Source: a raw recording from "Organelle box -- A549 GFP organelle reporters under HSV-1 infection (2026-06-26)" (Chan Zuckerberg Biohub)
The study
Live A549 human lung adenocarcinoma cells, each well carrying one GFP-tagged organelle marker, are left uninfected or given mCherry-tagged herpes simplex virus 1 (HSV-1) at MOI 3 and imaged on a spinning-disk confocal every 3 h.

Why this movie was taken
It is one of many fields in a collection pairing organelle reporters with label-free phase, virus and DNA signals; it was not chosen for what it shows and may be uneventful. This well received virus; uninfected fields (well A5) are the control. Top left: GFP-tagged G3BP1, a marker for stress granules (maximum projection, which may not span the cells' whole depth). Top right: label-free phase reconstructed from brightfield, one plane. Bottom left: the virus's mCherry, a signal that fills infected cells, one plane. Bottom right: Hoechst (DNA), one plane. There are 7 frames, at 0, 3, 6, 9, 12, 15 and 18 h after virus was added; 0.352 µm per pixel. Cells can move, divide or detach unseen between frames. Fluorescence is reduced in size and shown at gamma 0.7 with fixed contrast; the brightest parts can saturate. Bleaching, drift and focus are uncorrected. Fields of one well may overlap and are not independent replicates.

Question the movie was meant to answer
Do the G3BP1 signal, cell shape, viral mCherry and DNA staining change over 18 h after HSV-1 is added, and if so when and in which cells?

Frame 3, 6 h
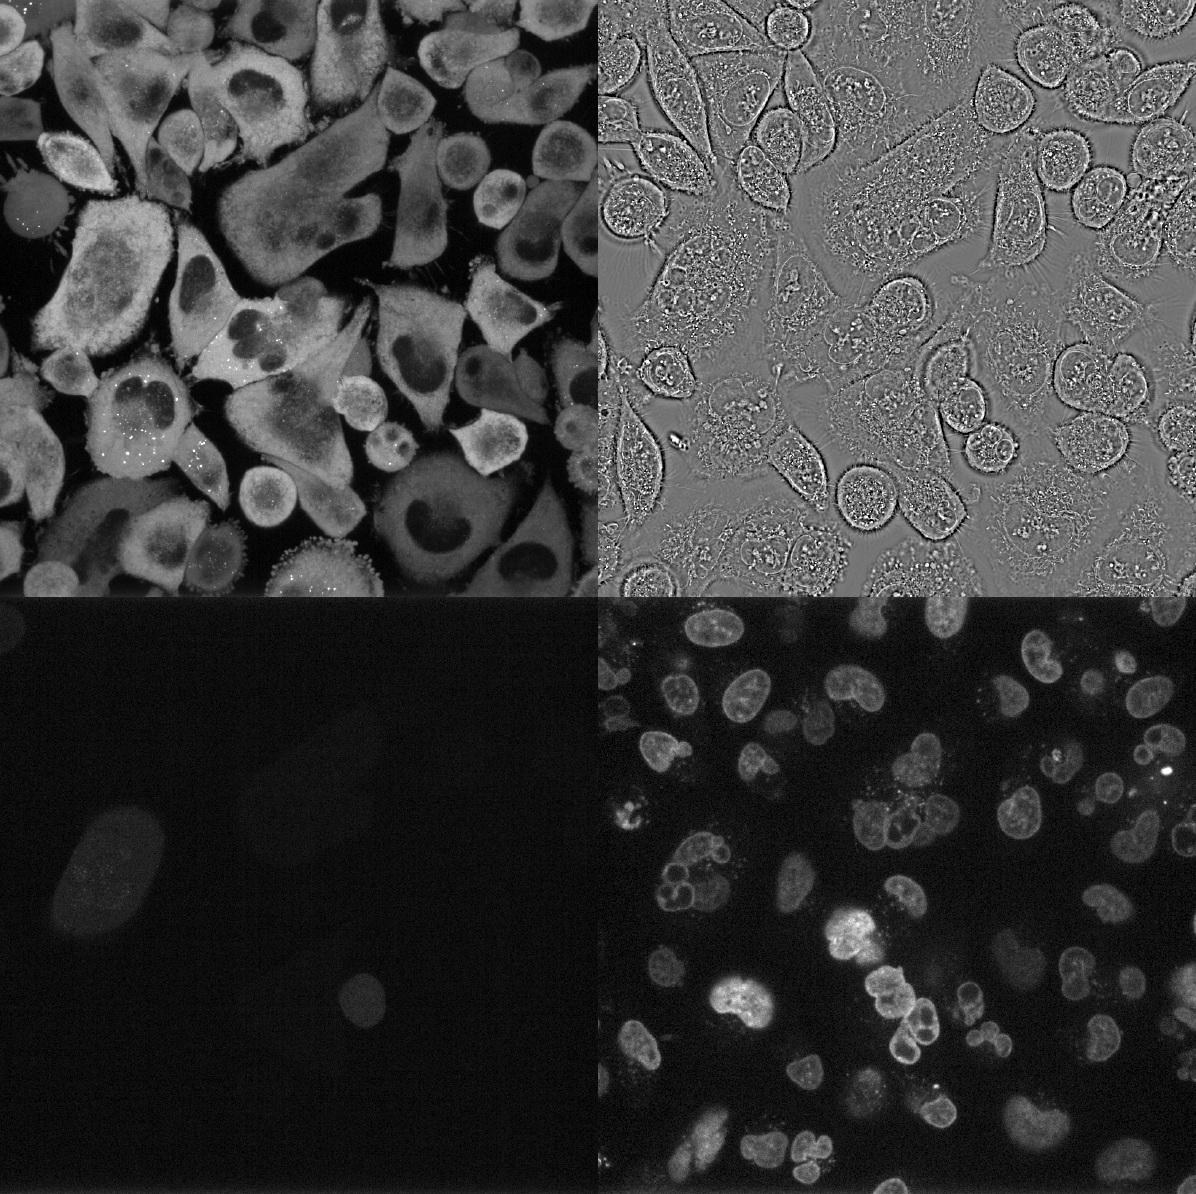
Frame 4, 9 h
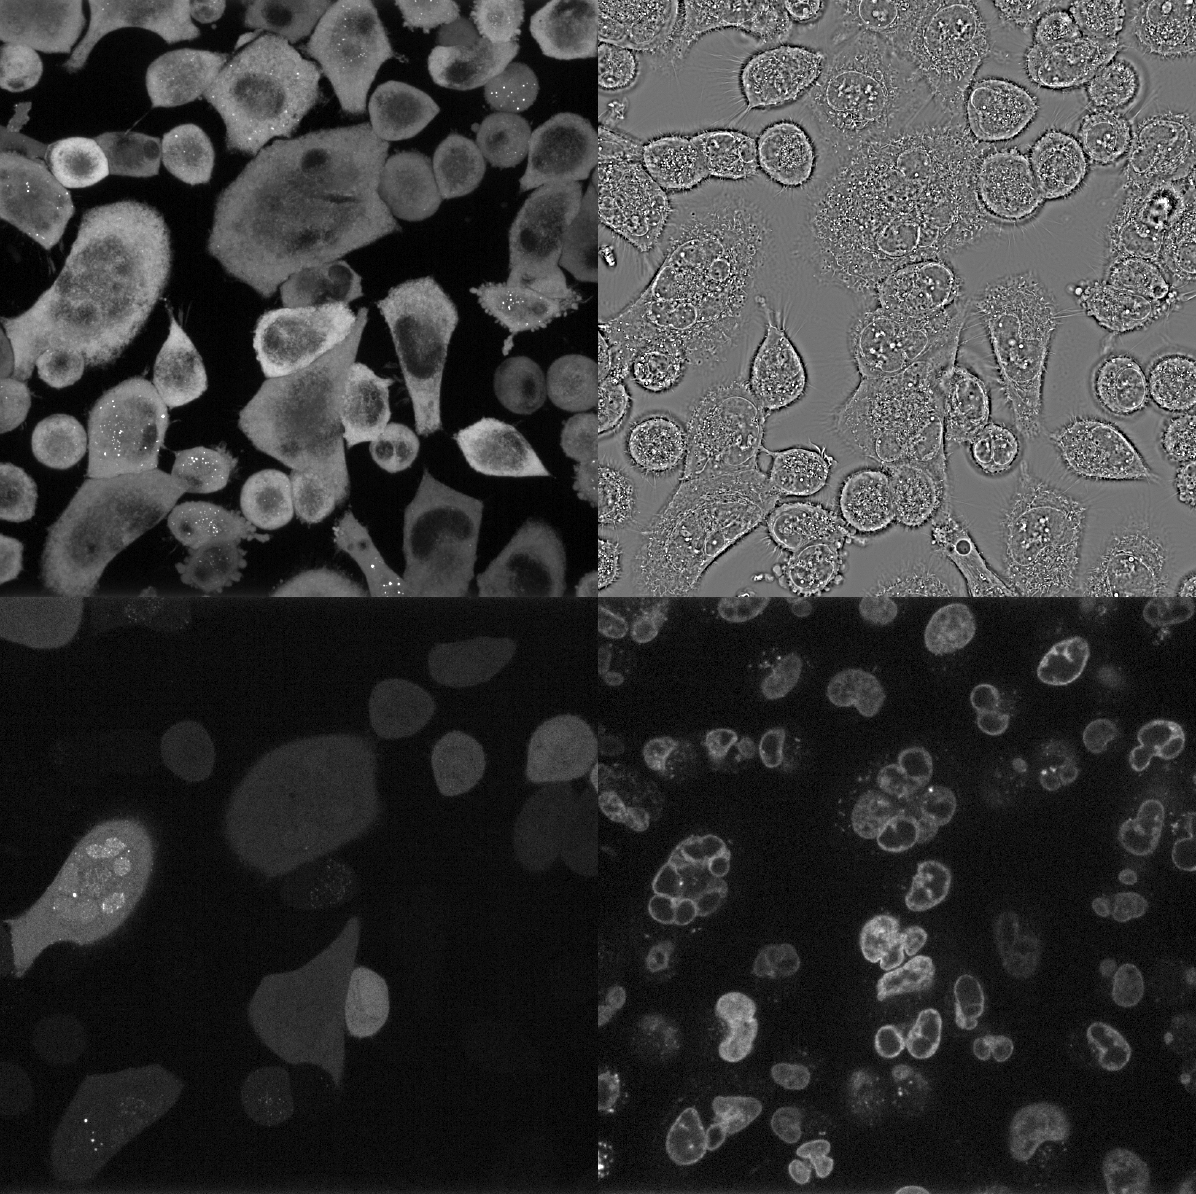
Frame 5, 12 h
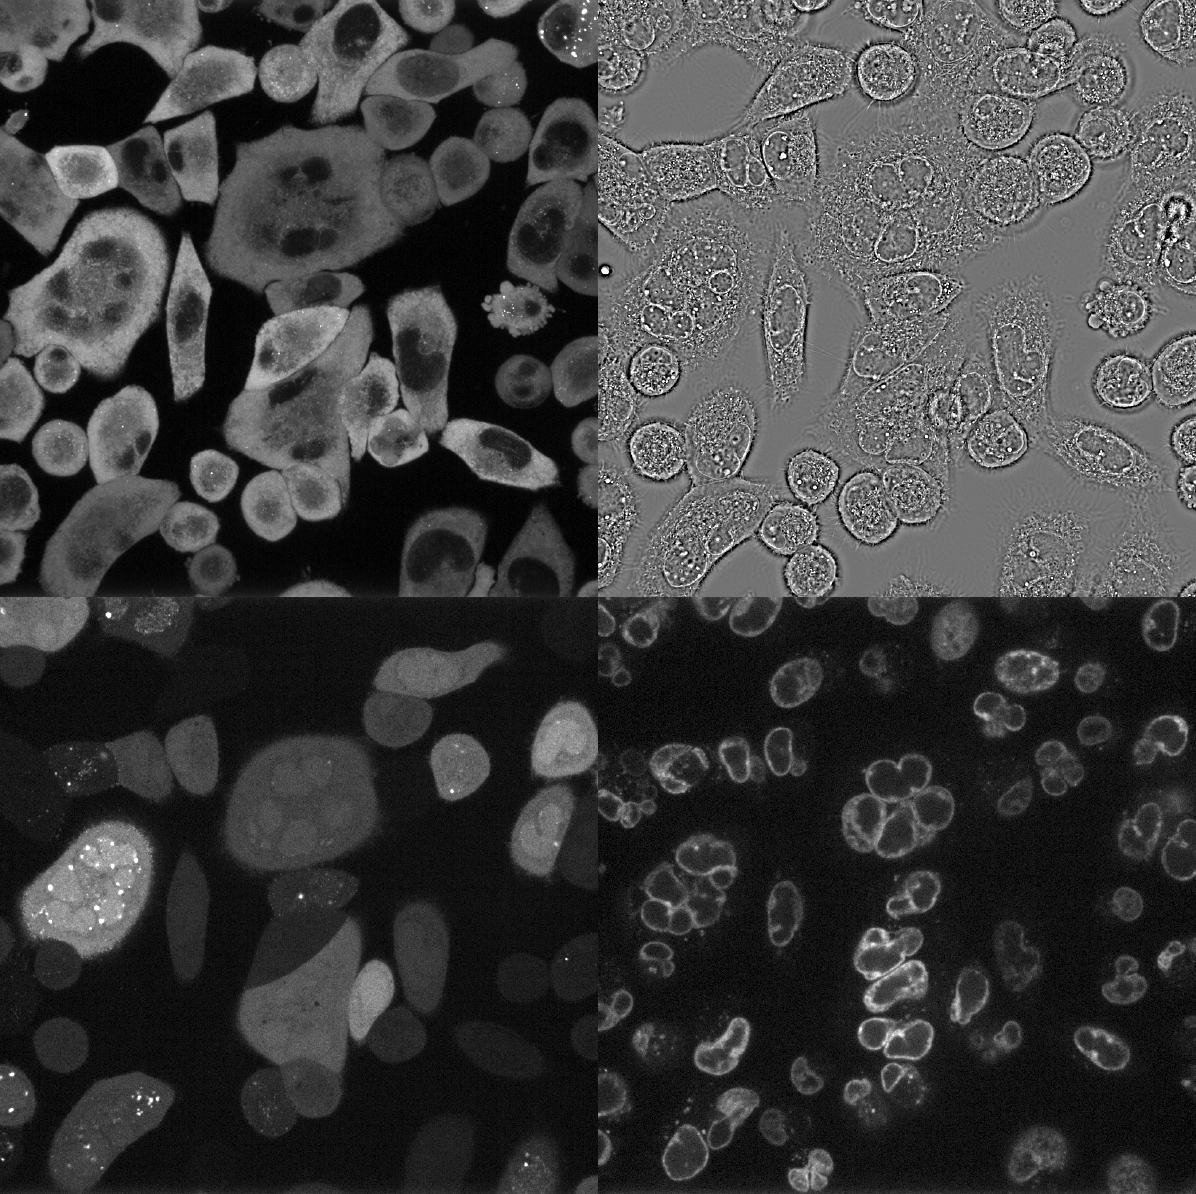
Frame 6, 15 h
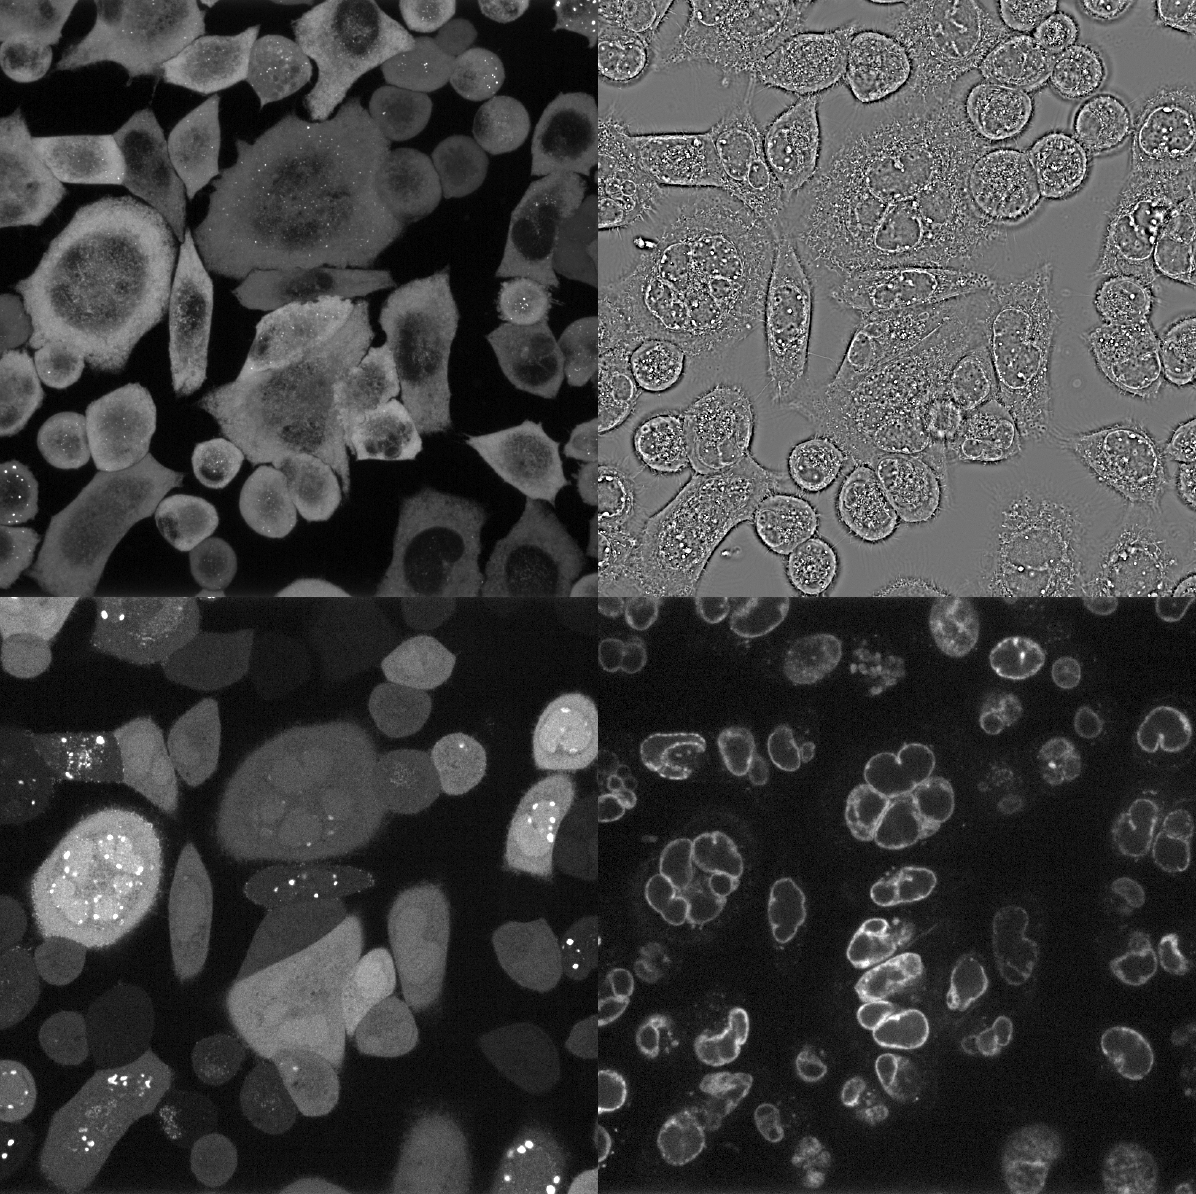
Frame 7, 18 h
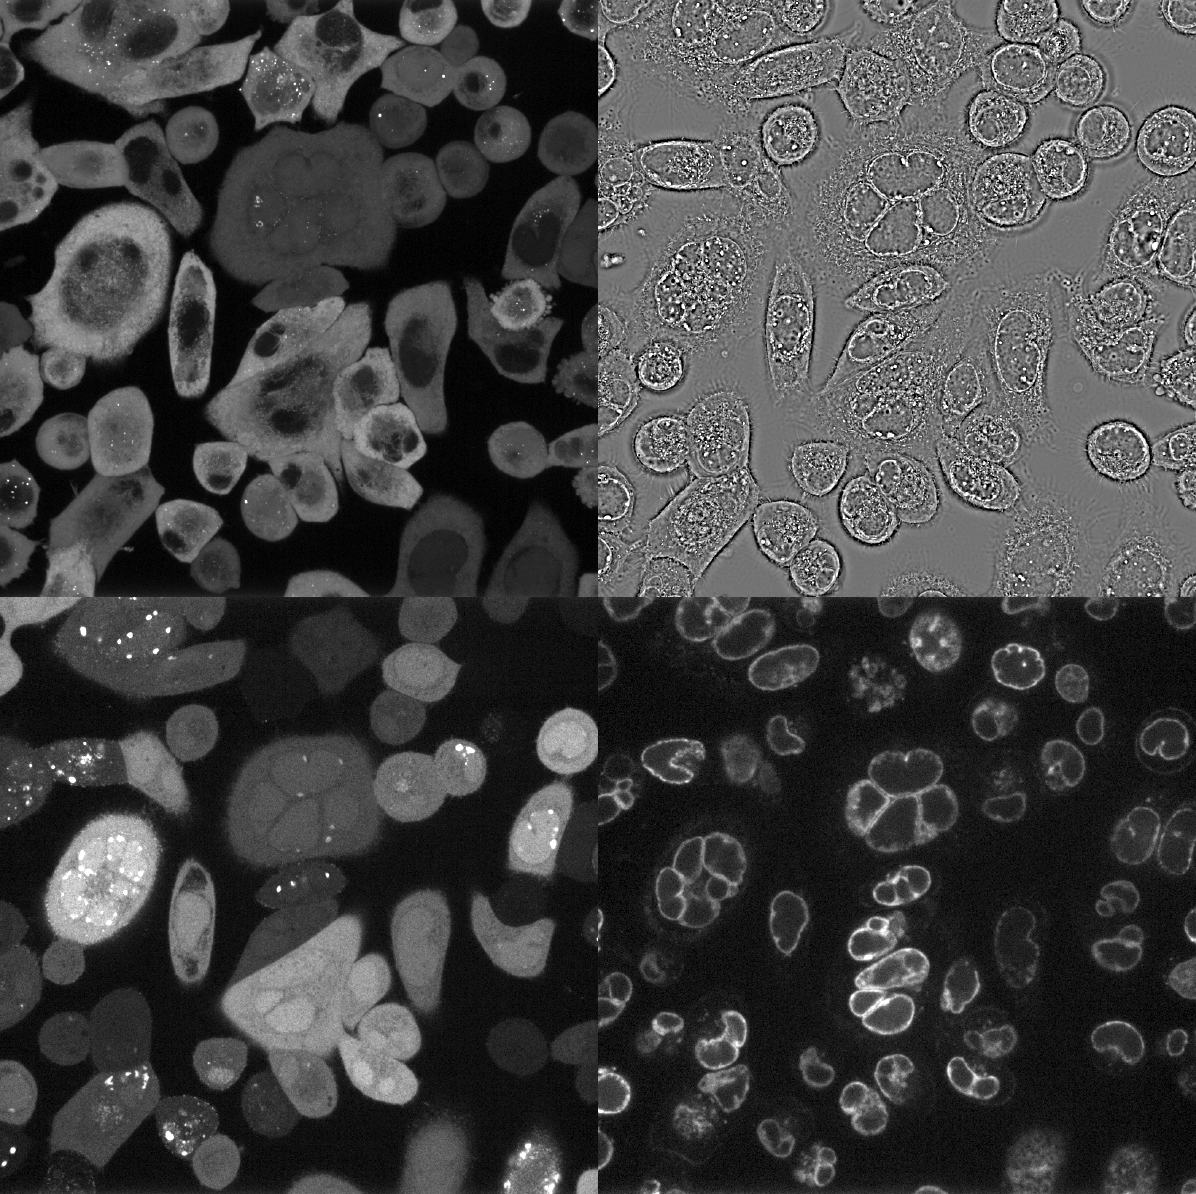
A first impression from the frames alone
Stress granules form and dissolve before the viral reporter appears in the same cells. G3BP1 condenses into bright puncta at 6-9 h in cells without clear mCherry. At least three of these cells lose most puncta and only later show mCherry, about one 3 h interval after loss in the notes. The order suggests a short window in which a cell senses virus or stress, followed by dispersal by viral proteins made before the reporter is visible (viral antagonists of the PKR pathway are known). Spontaneous recovery, or bystander stress followed by delayed infection, would give the same order.

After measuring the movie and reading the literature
Stress granules often fade before virus reporter appears
After herpesvirus is added, some lung cells form bright dots of the stress-granule protein G3BP1 while still dark for the virus reporter; of 22 such cells that could be followed, 7 lost most dots while still dark and then turned on the reporter, 8 lost them around the time it came on, 3 kept them as it came on, and 4 kept them and stayed dark.

Tests that could not be run come first: there is no marker of early infection, translation or eIF2alpha, no mutant virus, and almost no never-infected cell in the infected wells. The cause of granule loss is therefore untested.

What is seen. Stress granules are droplets of stalled mRNA formed when a cell shuts down translation. With a strict detector, G3BP1 granule clusters occur at 6 or 9 h in all four infected fields from two wells and in none of 14 uninfected frames from one well. All 34 clusters at 6-9 h lie in mCherry-dark cells, although 37-55% of cell-interior area is already positive at 9 h. Granule-bearing cells are thus late starters.

The first reader's three cells hold up. The spread cell falls from 38 to 21 to 5 granules, with mCherry at background at 12 h and positive at 15 h; two neighbours do the same.

How general is it? I followed every detector-selected cell rather than chosen ones, measuring ten of them. Of 22 scorable, 7 lost most granules while dark and then turned positive, 8 lost them in the interval of onset or could not be ordered, 3 kept granules as the reporter rose, and 4 kept granules and stayed dark while followed. So loss before the reporter is real but clearly resolved in about a third, and in no B5_14 cell. Other contrary cells are N, which keeps dim puncta while positive, and a large B5_15 cell full of puncta after mCherry is on.

What it may mean. In two cells chromatin moves to the nuclear rim in the interval of loss, before mCherry, which suggests infection was under way; in two others it does not yet. Known HSV-1 antagonists of PKR could disperse granules, but since mCherry must be translated, any end to translational arrest would give this order. Bystander granules followed by delayed infection are a live rival, with a published precedent in another virus.

Imaging artefacts are unlikely as a full explanation: granules vanish in cells whose GFP stays level (#6, #7) while other cells in the same movies keep theirs. The projection may still hide some granules, and faint mCherry below the single-plane floor could shorten the apparent gap.

The nearest opened paper reports HSV-1-induced granules in GFP-G3BP1 HT1080 cells at 24-36 h. Left as new are the earlier onset in A549 and the per-cell order. The genotype of the tagged virus is not given.

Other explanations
1) Bystander or paracrine granules in not-yet-infected cells that resolve, then delayed infection (about 0.25). For: such G3BP1 granules are published for feline calicivirus (PMC8976915) and vanish within 20 min; chromatin is mostly unmarginated at 9 h. Against: MOI 3 (inference) and margination in A and B as granules go. Not excluded.
2) Infection-independent recovery (about 0.15). The deciding comparison, loss rate in never-infected cells, cannot be run: nearly all cells become positive and controls have no granule clusters. Only T lost granules without mCherry, and it looked shrunken or dying.
3) RNase L-dependent bodies or another G3BP1 condensate; undecidable with one marker and compatible with the main account.
4) Projection, focus, rounding, bleaching (about 0.05 as full explanation). GFP is a maximum projection that may miss depth, and cells round up, so granules could leave the range or overlap; GFP median falls 106 to 73 in the main movie. Against: several cells clear with cell GFP unchanged or higher (#6 104 to 108, #7 102 to 118), while other cells in the same movies keep granules. mCherry is one plane with a detection floor, so faint earlier expression is possible. Gamma was reversed for granule contrast; mCherry is in grey levels.
5) Dying cells explain some persisters (T, D rounded or blebbing).

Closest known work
Nearest: PMC13431489 (opened, passages). HSV-1 MOI 1 in GFP-G3BP1 HT1080 cells raises granules at 24 and 36 h, needing viral replication (UV-inactivated virus gives none), inhibited by PERK inhibition or STING loss, and tracking reduced translation. Same: HSV-1, GFP-G3BP1, granules. Left as new: earlier onset (6-9 h) in A549 and the per-cell order of granule loss and viral reporter, in the passages read.
PMC4810271 (opened, passages): review; no granule accumulation with wild-type HSV-1 F and KOS, late granules with vhs-defective HSV-1; HSV-2 vhs blocks granules. Differs: early granules here, genotype unknown.
PMC6821131 (opened, passages): vhs and Us11 limit PKR; vhs-null mutants form granules. Mechanism only.
PMC12011305 (opened, passages): ADAR1 loss and PKR arrest with HSV-1, including A549; no granule timing in passages read.
PMC8976915 (opened, passages): bystander G3BP1 granules in calicivirus infection; precedent for the main rival.
PMC6570482, PMC10374626 (HSV-1 single-cell heterogeneity) and PMC13426940 (adenovirus RNA granules): not opened, abstracts only.

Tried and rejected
Simple contrast counts and loose clusters failed to separate infected from control, because textured or thin uninfected cells give false points. The strict detector has at least one false positive in infected cells (#11); its visual audit showed only up to 4 crops per frame. It also misses cells (for example C5_15 at 9 h gave 0 clusters although K visibly has granules), so counts are minimum examples, not prevalence. My first draft leaned on cells chosen by eye; the detector-selected set weakened the claim, moving R, K, #23 and #26 to "around onset". Scoring was by one unblinded reader on 3 h frames with hand-followed identity; some cells may be mis-followed. E had only 1 granule at 9 h and was dropped; V was followed only to 12 h. A check returned nothing and was rerun; the RNase L search was refused. Not testable here: phospho-eIF2alpha, immediate-early proteins, mutants, finer timing, loss in never-infected cells.

